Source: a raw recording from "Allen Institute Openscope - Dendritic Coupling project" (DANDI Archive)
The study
Awake, head-fixed mice, free to run on a wheel, watch Gabor-patch sequences or natural movies, first habituated and later with violated patterns, while two depths of a visual cortical area are imaged by dual-beam two-photon mesoscope. The project asks whether coupling between apical dendrites and somata depends on how well input matches predictions.

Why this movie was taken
It is one excerpt of many recordings, not chosen for its content, and may be uneventful. Female mouse 621603 (Rbp4-Cre;Camk2a-tTA;Ai93, 172 days), posteromedial visual area (PM); GCaMP6f in layer 5 pyramidal neurons brightens when calcium rises. Left: nominal 30 µm, aimed at apical dendrites. Right: nominal 265 µm, aimed at cell bodies. The planes are simultaneous, with separate fixed contrast; a bright cell can ghost at the same spot in the other panel. Clip 0 to 44.41 s, 160 frames, each averaging three raw frames (10.7 Hz), so about 0.28 s apart. Motion-corrected and denoised by the authors; shrunk; scale not recorded. Movies, with 1 s blanks between: 'worms' forward 0.7-9.7 s; 'Touch of Evil' reversed then forward 10.7-19.7 s; 'flower' forward 20.7-29.7 s; 'flower' reversed 30.7-39.8 s; 'worms' reversed from 40.8 s to clip end. Running speed averages 1 cm/s in the first 2.2 s, then 0.

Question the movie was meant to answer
Does calcium signal change in either plane, where and when, and does it relate to the movies or their reversals?

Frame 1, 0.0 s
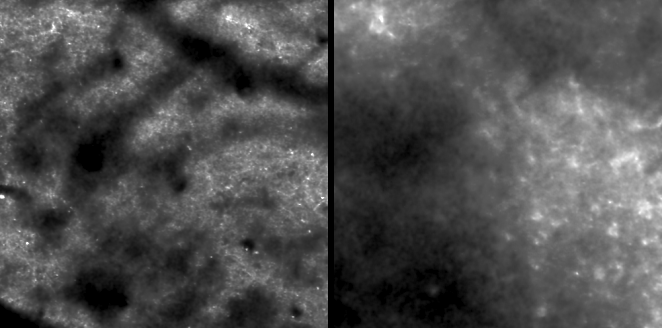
Layer 5 pyramidal neurons in area PM send apical dendrites up to a branched tuft near the pia, where long-range cortical and thalamic axons arrive, while their somata receive more local and feedforward drive. In other work, strong tuft input can open calcium channels and trigger dendritic calcium spikes that promote bursts, and backpropagating somatic spikes can load the dendrites with calcium. GCaMP6f reports these calcium rises with a decay of several hundred milliseconds, so the experiment can ask whether tuft and deeper compartments rise together, and whether reversing a familiar movie changes that.

At the start the mouse is walking slowly and the first movie is not yet on. The shallow tissue is a dense felt of fine processes and bright points, as expected of tuft branches and possibly spines, interrupted by branching blood vessels that contain no indicator. Deeper down, rounded patches, small spots and a few short processes stand out from hazy neuropil on one side; they are probably somata and cross-cut apical trunks, since 265 µm is shallow for many layer 5 somata. The dim remainder may lie under vessels that block light, so darkness there need not mean silent cells. One frame cannot separate active calcium from strong resting expression.

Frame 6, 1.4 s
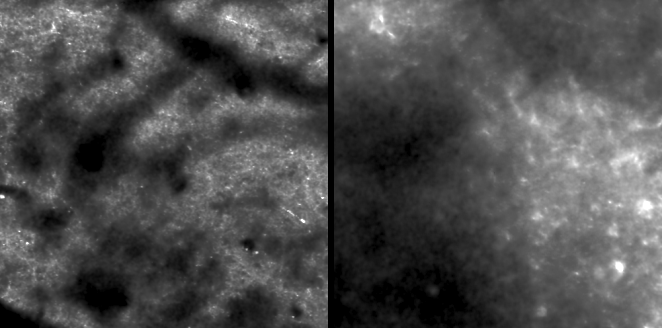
Individual layer 5 compartments are firing sparsely while the surrounding neuropil stays almost flat. In one corner of the shallow plane a group of thin, forked processes is already brightening at 0.3 s, peaks at 0.6 s and has largely faded by 1.1 s. Calcium rising along whole lengths of neighbouring branches suggests a regenerative dendritic event or a backpropagating burst rather than input to single spines. It begins before the first movie appears at 0.7 s, so it is not a visual response to it; the slow walking or internal activity is likelier.

After onset, a compact body in the deep plane begins to brighten at 1.1 s and is brighter at 1.4 s, when a larger patch nearby also rises. These are probably somata, or thick trunks, firing bursts. A short, thin shallow process rises over the same interval and peaks with the compact body. It lies well to one side of that body, so it is not a ghost; one neuron's tuft and trunk would fit, but a single coincidence does not prove it. The timing suits a visual response, though walking or spontaneous activity could equally drive it.

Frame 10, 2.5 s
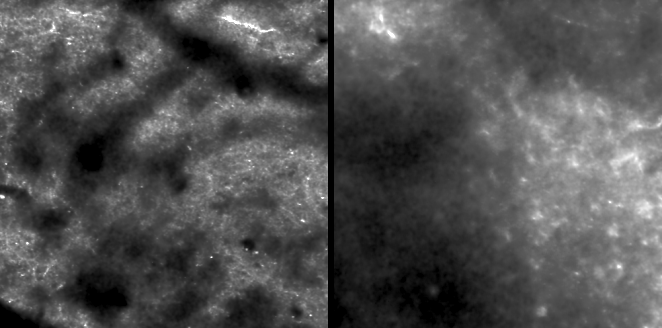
Layer 5 activity passes from one set of compartments to another rather than rising together. The compact deep body fades steeply after 1.4 s; the larger patch holds to 1.7 s and then declines, as expected when a short burst ends and calcium is cleared. The most extensive deep event so far is an elongated, bent process, probably an obliquely cut dendrite. It starts to rise at 1.4 s, peaks along its length at 1.7 s and has lost about two-thirds of its signal by 2.2 s, so a brief burst is enough to explain it.

In the shallow plane, the earlier branch fades while a long process beside the large vessel climbs from 1.7 to 2.5 s. Its stepwise build-up suggests repeated spikes or sustained tuft input summing in GCaMP6f. At 2.5 s short shallow branches near one edge and the lower arm of the bright upper deep process also rise, but shared timing does not prove one cell. The faint line near the matching spot in the deep plane is probably a ghost of the long branch. The first movie continues as running stops, so visual drive and behavioural state remain confounded.

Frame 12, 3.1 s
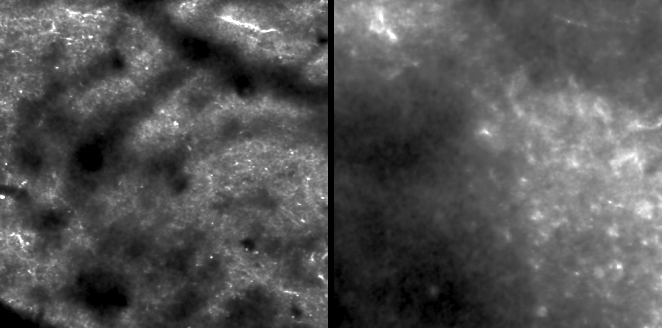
Much of the tuft plane now switches on in the largest shallow event so far, in two steps. Short branches near one edge, rising at 2.5 s, peak at 2.8 s with the lower arm of the upper deep process; branches at two other, opposite edges follow and peak at 3.1 s. The diffuse neuropil rises at the same time, by up to about a tenth in the shallow plane and less in the deep one. Steep onsets along whole branches suggest dendritic spikes or backpropagating bursts, and the spread, with the neuropil rise, suggests input shared by many neurons. The vessels hardly change, so stray light is unlikely, but a slight tissue shift could contribute to the diffuse part. The long process beside the vessel stays bright, so its activity is probably sustained.

The compact deep body that fired at 1.4 s flares again at 2.8 s, and so does the short shallow process to its side, a second joint event that makes one neuron more plausible. A different body, at the edge of the dim zone, climbs from 2.5 to 3.1 s; a small shallow cluster offset from it peaks with it, too far sideways for a ghost, but a shared cell is not established. Walking has just stopped while the movie continues, so behavioural change, movie content and internal activity are all possible drivers.

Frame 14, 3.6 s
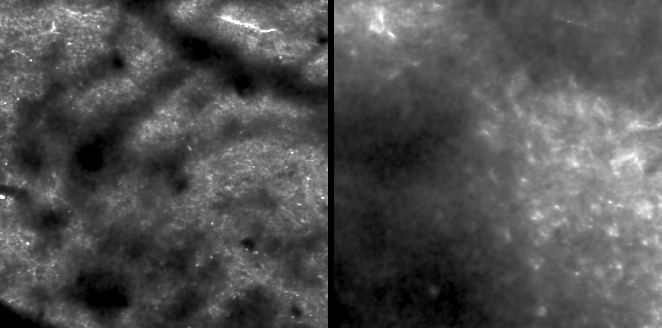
The tuft branches that switched on together by 3.1 s are now shutting down together. They are already dimmer at 3.4 s and mostly back in the neuropil felt by 3.6 s, which fits one brief burst or dendritic spike followed by calcium clearance and indicator decay, without renewed drive. Matching onset and fall keep one wide tuft or a shared input possible, but similar GCaMP6f decay would also make separate cells fade alike.

The long process beside the large vessel stays bright throughout, so its neuron is probably still spiking or its branch still receiving strong drive, independently of the group that faded.

In the deep plane, the compact body that climbed to 3.1 s falls steeply, as do the small spot lower in the bright zone and the lower arm of the upper process. The shallow points near the compact body fade too, a parallel that still does not establish a link. The first movie continues with the mouse still, so neither its onset nor running explains this decline.

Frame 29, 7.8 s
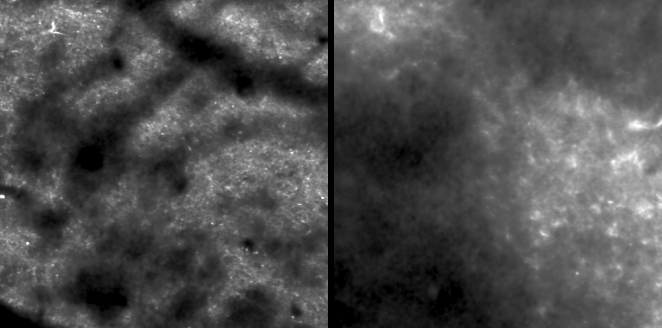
Layer 5 activity now shifts to a thick deep process beside the vessel shadow, probably an obliquely cut apical dendrite or a soma with its dendrite. It brightens by 4.5 s, peaks by 5.0 s, then falls but remains above its starting level at 7.8 s. GCaMP6f alone should decay faster, so further spikes probably follow the initial burst. The shallow tissue at the matching position shows no comparable rise, though this cell's tuft could lie elsewhere or outside the field.

A second long event runs low in the bright deep zone, where calcium brightens one rim of a cell with a dark centre, probably a soma whose nucleus excludes GCaMP6f. It peaks near 5.9 s and again near 7.3 s, as repeated spiking would produce. Around 5.6 to 5.9 s a small deep spot and a shallow point offset from it brighten briefly together.

Meanwhile the long shallow process by the large vessel dims stepwise and is nearly lost in the neuropil by 6.4 s, as expected if its sustained drive wanes. The faint deep line at its position fades too, strengthening the ghost reading. Near 7.0 to 7.3 s a forked shallow branch flares, then is dimmer by 7.8 s, without a clear matching deep rise. The mouse is still and the first movie continues, so neither running nor a movie switch explains these separate timings.

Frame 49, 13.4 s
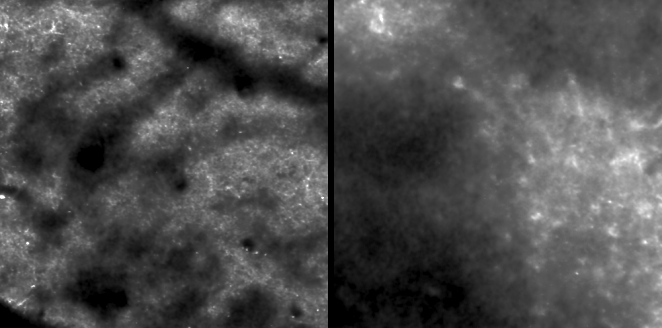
Layer 5 firing stays sparse and brief across the movie change, with no collective response to it. At 8.7 to 8.9 s, late in the first movie, two neighbouring deep bodies, probably somata or thick trunks, flare one after the other and are back near baseline by 9.8 s. The lower one is the compact body that fired at 1.4 and 2.8 s, and its short shallow process fires with it for the third time. The repetition, at a constant sideways offset, favours tuft and trunk of one neuron. A second shallow point peaks with the other body.

A deep process near the field's other side is active from 9.2 to 10.1 s, across the end of the movie. During the blank, at 10.1 s, the forked shallow branch flares again from a steadily visible level, probably a new burst on strong resting expression. A short branch at the field edge flares from 10.6 to 10.9 s, already rising as 'Touch of Evil' begins. At 12.0 s a compact deep structure bordering the vessel shadow fires strongly, and a smaller spot follows at 12.6 to 12.8 s.

Shallow branches at two separate places along one edge peak at 13.1 s and are still bright at 13.4 s, as a compact body at the rim of the dim zone climbs. It is not the rim body of 3.1 s, and the branches differ too, so this is another group. It comes about 2.4 s into the movie. The thick process by the vessel shadow keeps dimming.

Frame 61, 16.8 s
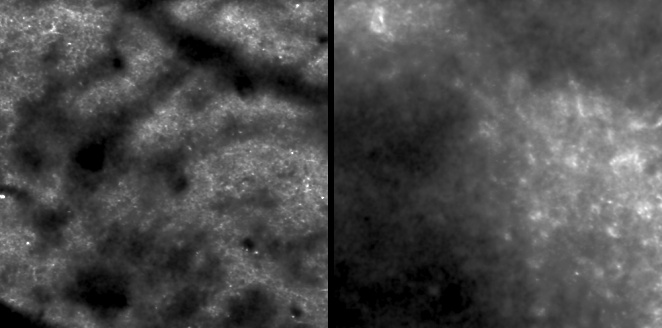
The compact deep body at the rim of the dim zone keeps firing after the shallow branches that lit up with it have gone quiet. Its calcium climbs from 13.4 s to a peak near 14.2 to 14.5 s, drops steeply by 15.1 s and is almost lost by 16.8 s. That profile fits repeated spikes summing in GCaMP6f, then stopping. The shallow branches have largely faded by 14.0 s, so this episode weakens the one-cell reading of the pairing. If they do belong together, the tuft event was brief and the deeper compartment outlasted it; separate cells sharing a momentary input is at least as plausible.

A faint process running from the body toward the bright zone may be its dendrite, but it changes little as the body fades. A small deep spot farther along the bright margin flares at 14.5 s and declines by 15.1 s, and a fainter one brightens slightly later, probably brief bursts.

Afterward both planes are mostly quiet, apart from a short shallow branch near one edge at 16.5 s. 'Touch of Evil' turns from reversed to forward at an unstated time within this movie, and no field-wide response marks such a switch.

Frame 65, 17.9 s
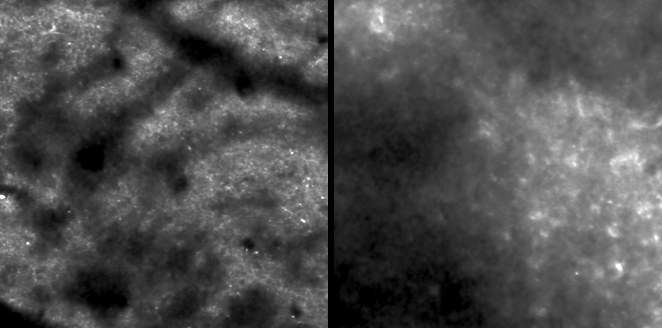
Layer 5 activity breaks its quiet with a sudden event that links both planes. From 16.8 to 17.6 s the deep compartments hold nearly steady. By 17.9 s the compact body low in the bright deep zone has flared, and a smaller spot near the field edge rises with it. Onset within about 0.3 s fits a spike burst. The body sits on the rim of a faint ring with a dark centre, so it may be part of a soma whose nucleus excludes GCaMP6f, or a dendrite or trunk beside that soma.

In the shallow plane, the same short process that fired with this body at 1.4, 2.8 and 8.7 s brightens along its length at 17.9 s. Four joint events at one fixed sideways offset cannot be a ghost, which would fall at the matching spot, and are hard to explain as separate cells meeting by chance. One neuron whose tuft branch spreads sideways from its trunk is now the best reading, although two cells with a common input remain possible until the connection is traced.

The mouse is still and 'Touch of Evil' began about 7 s earlier, so running and movie onset do not explain it. Particular movie content, the unstated reversal point or internal activity could.

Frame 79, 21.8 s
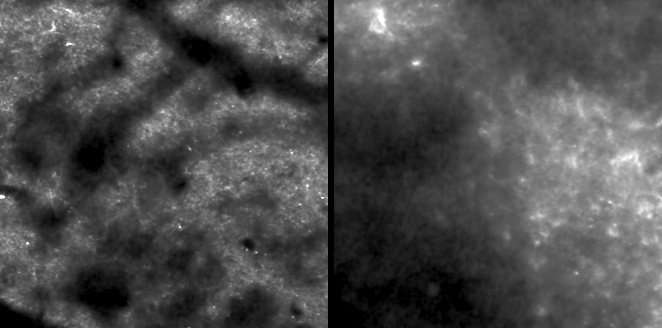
The layer 5 population keeps passing brief activity between small groups of compartments, and some pairs across the planes recur. The 17.9 s flare is largely gone by 18.4 s, when a body at the rim of the dim zone brightens without a shallow partner and fades by 19.0 s. At 20.1 s a process just beside it fires strongly, and a shallow cluster offset to its side peaks in the same frame. These are the two structures that peaked together at 3.1 s, which favours one neuron's tuft and trunk.

At 19.6 s one of the deep bodies of 8.9 s and the shallow point that accompanied it also fire together again. By 19.8 s several widely separated shallow branches are bright; most have faded by 20.4 s. 'Touch of Evil' ends at 19.7 s, but the deep body was already rising at 19.3 to 19.6 s, so this group at least is not an offset response.

A deep spot faintly visible from about 20 s jumps at 21.5 s and is brighter at 21.8 s, about 1 s into 'flower'. A short shallow branch beside it follows the same rise, as at 5.6 to 5.9 s. The upper deep process strengthens too, with another short branch near it. The repeated offset pairings argue against ghosts and for shared cells, but the deep tissue elsewhere stays flat, so this is no population-wide onset response.

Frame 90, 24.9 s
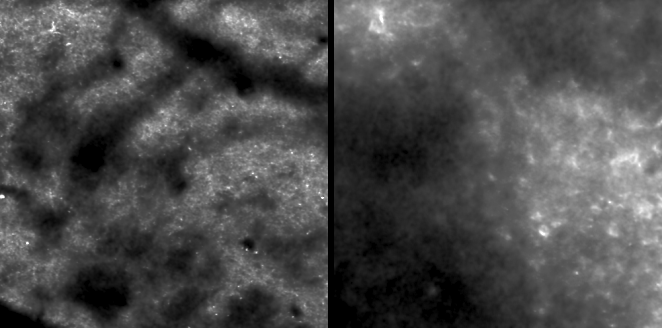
A layer 5 soma fires the strongest deep event of this interval, with no visible tuft counterpart. Low in the bright zone, a cell near rest at 23.7 s is intensely bright by 24.3 s, then by 24.9 s has dimmed to a ring around a dark centre. The ring marks cytoplasm around a nucleus that excludes GCaMP6f, making this one of the clearest somata so far; its filled look at the peak is probably display saturation. The abrupt rise and steep fall fit one short spike burst. It is the cell whose rim brightened between about 5 and 8 s, not the body that flared at 17.9 s, which lies well away from it.

The shallow tissue above and around it stays flat, so its tuft was too weakly active to detect, uninvolved, or outside the field. In mouse V1, around 40% of somatic calcium events weaken before reaching the tuft (PMC6974354).

Earlier, the deep spot active at 21.8 s has lost most of its signal by 22.9 s, while its shallow partner falls only by about half and stays raised. A compact body at the rim of the dim zone flares at 22.3 s and fades. These staggered events during 'flower', with the mouse still, again suggest sparse single-cell activity.

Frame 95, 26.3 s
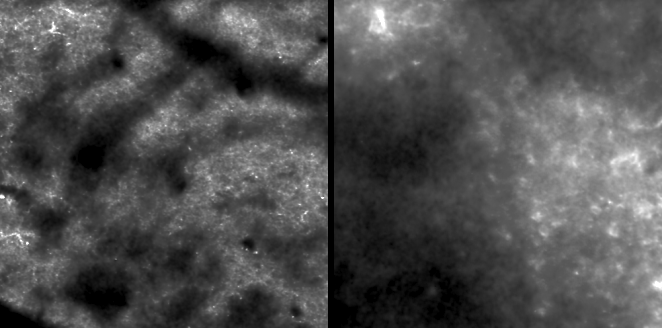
Layer 5 compartments in both planes become active together at 26.3 s, after a stretch of isolated activity. The ringed soma has lost most of its signal by 25.1 s, as expected after a short burst. Just then the small deep spot that fired at 21.5 to 22.3 s, below the upper deep process, flares again; it stays bright to about 25.7 s and is nearly gone by 26.3 s. The short shallow branch offset to its side rises and falls with it for the third time, after 5.6 to 5.9 s and 21.8 s, so trunk and tuft of one neuron are a good candidate.

Near the edge of the deep bright zone, a compact body starts rising at 26.0 s and is intense by 26.3 s, as the upper deep process also brightens. Tuft branches at opposite edges of the shallow field light up along their lengths within that last frame, and fainter ones begin to rise close to the upper deep process. The branch at one edge is at the site active at 3.1 s, but the deep body that rose then stays quiet. The same stretch of tuft can thus light up in different company.

'Flower' has run for over 5 s with the mouse still, so shared input, perhaps content-driven, is more plausible than an onset or running response.

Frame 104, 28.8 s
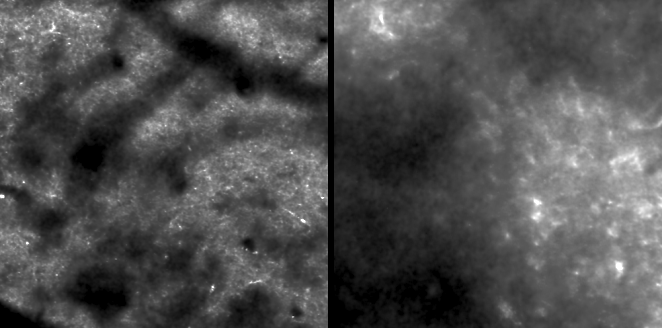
A new layer 5 group becomes active late in 'flower', after the 26.3 s group splits apart. The tuft branch at one edge has faded by 26.8 s, while the upper shallow branches and the upper deep process peak together at 26.5 s and then decline. They lie close to one another, the branches spreading sideways, so one neuron's tuft and trunk is a fair candidate, though some ghosting cannot be excluded. At 28.2 to 28.5 s the lower arm of that deep process brightens without those branches but with a different short shallow branch, the two structures that also rose together at 2.8 s. The lower arm therefore behaves as a separate dendrite or cell. The edge body dims, then partly recovers at 27.9 s, probably with renewed spiking.

By 28.5 s two neighbouring deep spots at the bright margin flare. The compact body low in the bright zone begins to rise too and surges by 28.8 s, and its short shallow process surges with it for the fifth time. That constancy supports one neuron. Other shallow processes that light up at 28.8 s lie offset from the deep spots, so shared input is as plausible as shared cells. 'Flower' is still playing with the mouse still, so neither its end nor running explains this.

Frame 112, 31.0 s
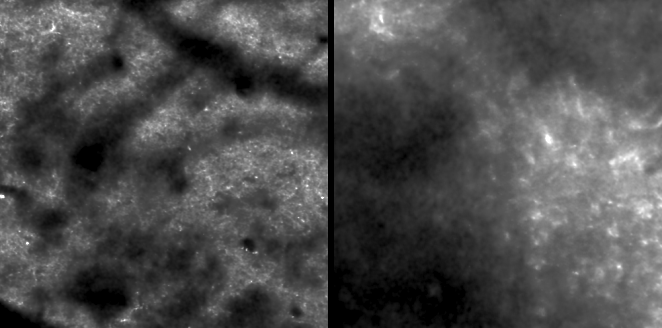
The late-'flower' group of layer 5 compartments shuts down before the movie ends, and one of its members fires weakly in the blank. The paired deep spots fall steeply by 29.0 s and are near baseline by 29.6 s. Most of the separate shallow processes are gone by 29.6 s too, so single bursts followed by calcium clearance fit both planes. A small spot near the edge flares at 29.3 to 29.6 s and fades. The surge low in the bright zone shrinks to a small point, then that point brightens again at 30.2 to 30.4 s and its short shallow process rises with it, about half as strongly as at 28.8 s. Weak joint events as well as strong ones suggest that calcium scales together in the two compartments. No other compartment joins clearly, so this is not a broad offset response.

A spot in the upper bright zone appears at 30.7 s and is larger and brighter by 31.0 s, probably a trunk or soma charging with repeated spikes. Its first rise coincides with reversed 'flower' onset, probably too early for visual drive, though the later growth could be driven. By 31.0 s a short shallow branch at the lower edge brightens, far from it, so no pairing is established.

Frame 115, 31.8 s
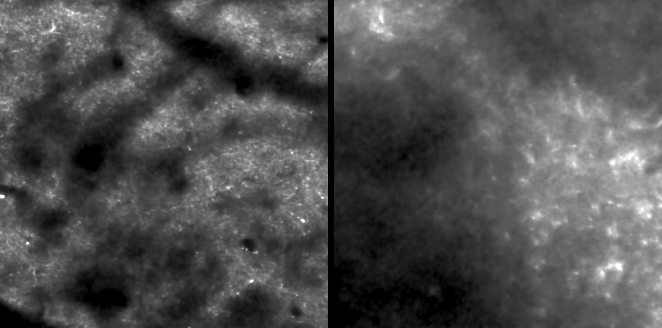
A layer 5 compartment low in the deep bright zone fires again just as the earlier event ends. The upper spot is already dimmer at 31.3 s and nearly gone by 31.6 s, so a single brief burst now fits better than the sustained charging I suggested at 31.0 s.

The point left after the 28.8 s surge is small at 31.3 s, then brightens abruptly by 31.6 s. By 31.8 s the signal forms an arc, with the far side beside it brightening last. This could be perisomatic cytoplasm and an adjoining dendrite filling with calcium, or two touching cells recruited in turn. The site has now fired seven times, which marks a repeatedly active neuron rather than just high resting signal.

In the shallow plane two separate places brighten by 31.6 s. One is the short process that accompanied every earlier burst at this site; it jumps with the deep point and is still bright at 31.8 s. That steady partnership, at a fixed sideways offset, makes trunk and tuft of one neuron the best reading, though no continuous dendrite is seen. The other point has no such history. This comes about 0.9 s after reversed 'flower' onset, compatible with visual drive, but earlier bursts at this site came at many phases of the movies and even in a blank, and the surrounding tissue stays flat.

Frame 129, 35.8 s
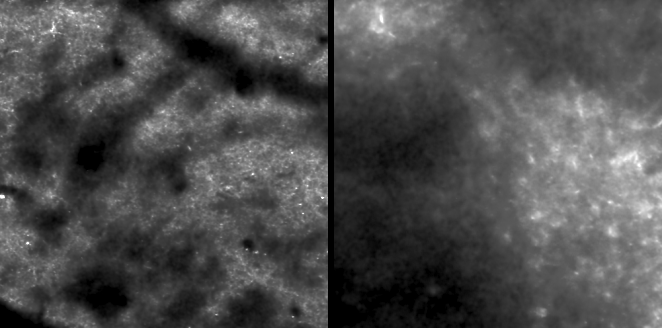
The layer 5 compartments low in the deep bright zone stop firing, and activity passes to a compact body just above them. The arc has collapsed to small points by 32.4 s, so one short burst fits, but whether it was one cell or two remains open. The body above, faintly visible beforehand, starts to rise by 33.2 s, peaks at 33.5 s with a fainter neighbour and is back near its starting level by 34.4 s, probably a soma or trunk firing a brief burst.

In the shallow plane, the process active at 31.8 s has faded by 32.4 s. A beaded branch near one edge brightens at 33.0 s; at 33.5 s short processes at opposite edges light up, and most have faded by 34.4 s. They lie offset from the deep body and have no earlier history with it, so shared input is as plausible as a shared cell.

If reversal mirrors the movie exactly, 33.8 s shows nearly the same content as 26.6 s, close to the previous paired-edge event. The branches lit now are almost entirely different ones, and the deep partner differs too, so the match in timing gives no good evidence for content drive. Both planes then stay quiet to 35.8 s while the movie continues and the mouse is still.

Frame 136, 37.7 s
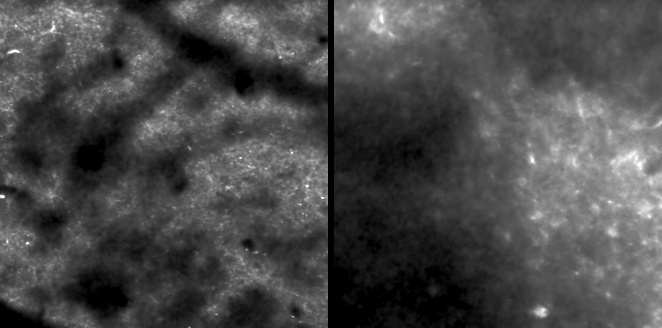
Layer 5 firing resumes as a relay of separate deep bursts, ending with a tuft event. A rounded body in the upper bright zone starts rising at 36.0 s, is intense at 36.3 s, and is nearly back to baseline by 37.1 s, as a soma firing one strong burst would. A small spot below it flares and fades over the same interval, possibly its dendrite or another cell.

A compact body at the lower edge is bright by 36.9 s, holds to 37.4 s and then dims, so its spiking probably lasted longer. A short process near the vessel shadow flares at 37.4 s, while the thick one that burst near 5.0 s stays silent, and a small spot at the bright margin strengthens and stays bright.

At 37.7 s a short shallow branch near the field edge lights up along its length, with no deep event beneath it. It follows these bursts without a demonstrable partner. Exact mirroring would place the content of the ringed soma's 24.3 s burst near 36.2 s, but a body higher in the zone fires then, so this adds no support for content drive.

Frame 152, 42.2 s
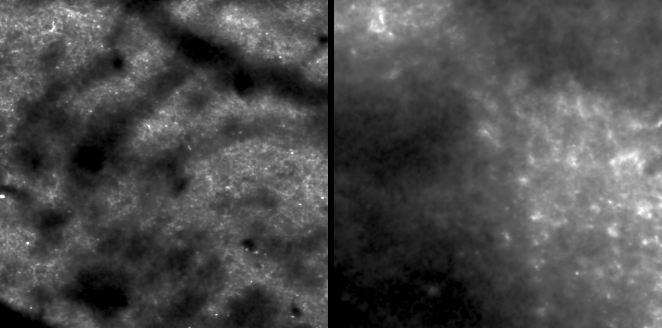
Layer 5 activity winds down before reversed 'flower' ends and restarts only weakly after reversed 'worms' begins. The short shallow branch near the edge is strongest at 38.0 to 38.3 s and gone by 39.4 s, longer than most tuft events here, so its drive probably continued. At 38.3 s two other shallow processes, one at the opposite edge, light up along their lengths and fade by 38.8 s, without a visible deep partner. The small spot at the bright margin is back near rest by 38.5 s, and the lower-edge body has dropped to a faint residue by 39.1 s, as expected when spiking stops and calcium is cleared. At 39.1 s the rim of the dim zone glows faintly, and the shallow cluster that fired with it at 3.1 and 20.1 s brightens weakly.

The blank and the first half second of reversed 'worms' bring no broad response. A lone shallow point at 39.9 s comes too soon after the movie's end to be a convincing offset response.

At 41.9 s, about 1.1 s into the movie, a deep spot along the bright margin flares and is already dimmer at 42.2 s, when the process at the rim of the dim zone and its shallow cluster are only slightly raised. Visual drive is possible, yet most compartments stay flat.

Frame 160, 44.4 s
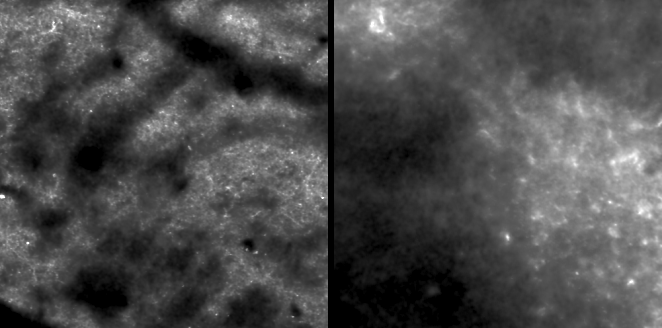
Layer 5 activity strengthens about 1.7 s into reversed 'worms', but still as short local bursts. The process at the rim of the dim zone surges by 42.5 s, shows calcium along its length by 43.0 s and is near rest by 43.6 s, so it is probably a trunk or dendrite. The shallow cluster to its side jumps in the same frame and falls with it, as at 3.1 and 20.1 s. The constant sideways offset rules out a ghost, and three strong joint events make one cell's tuft and trunk the best reading.

A rounded body near the field edge, probably a soma, flares at 42.7 to 43.0 s and decays by 43.6 s, while a small spot below it is active slightly longer. A branched tuft process far away lights up at 43.3 s, peaks at 43.6 s and fades by 44.1 s, without a visible deep partner. Two other deep spots fire at 44.4 s.

Across this clip, then, both planes show sparse transients with no consistent response to movies or reversals. Coupling between planes is clearer than any visual relation: three deep sites fired repeatedly with their own offset shallow branches, while other bursts in either plane had no visible partner.

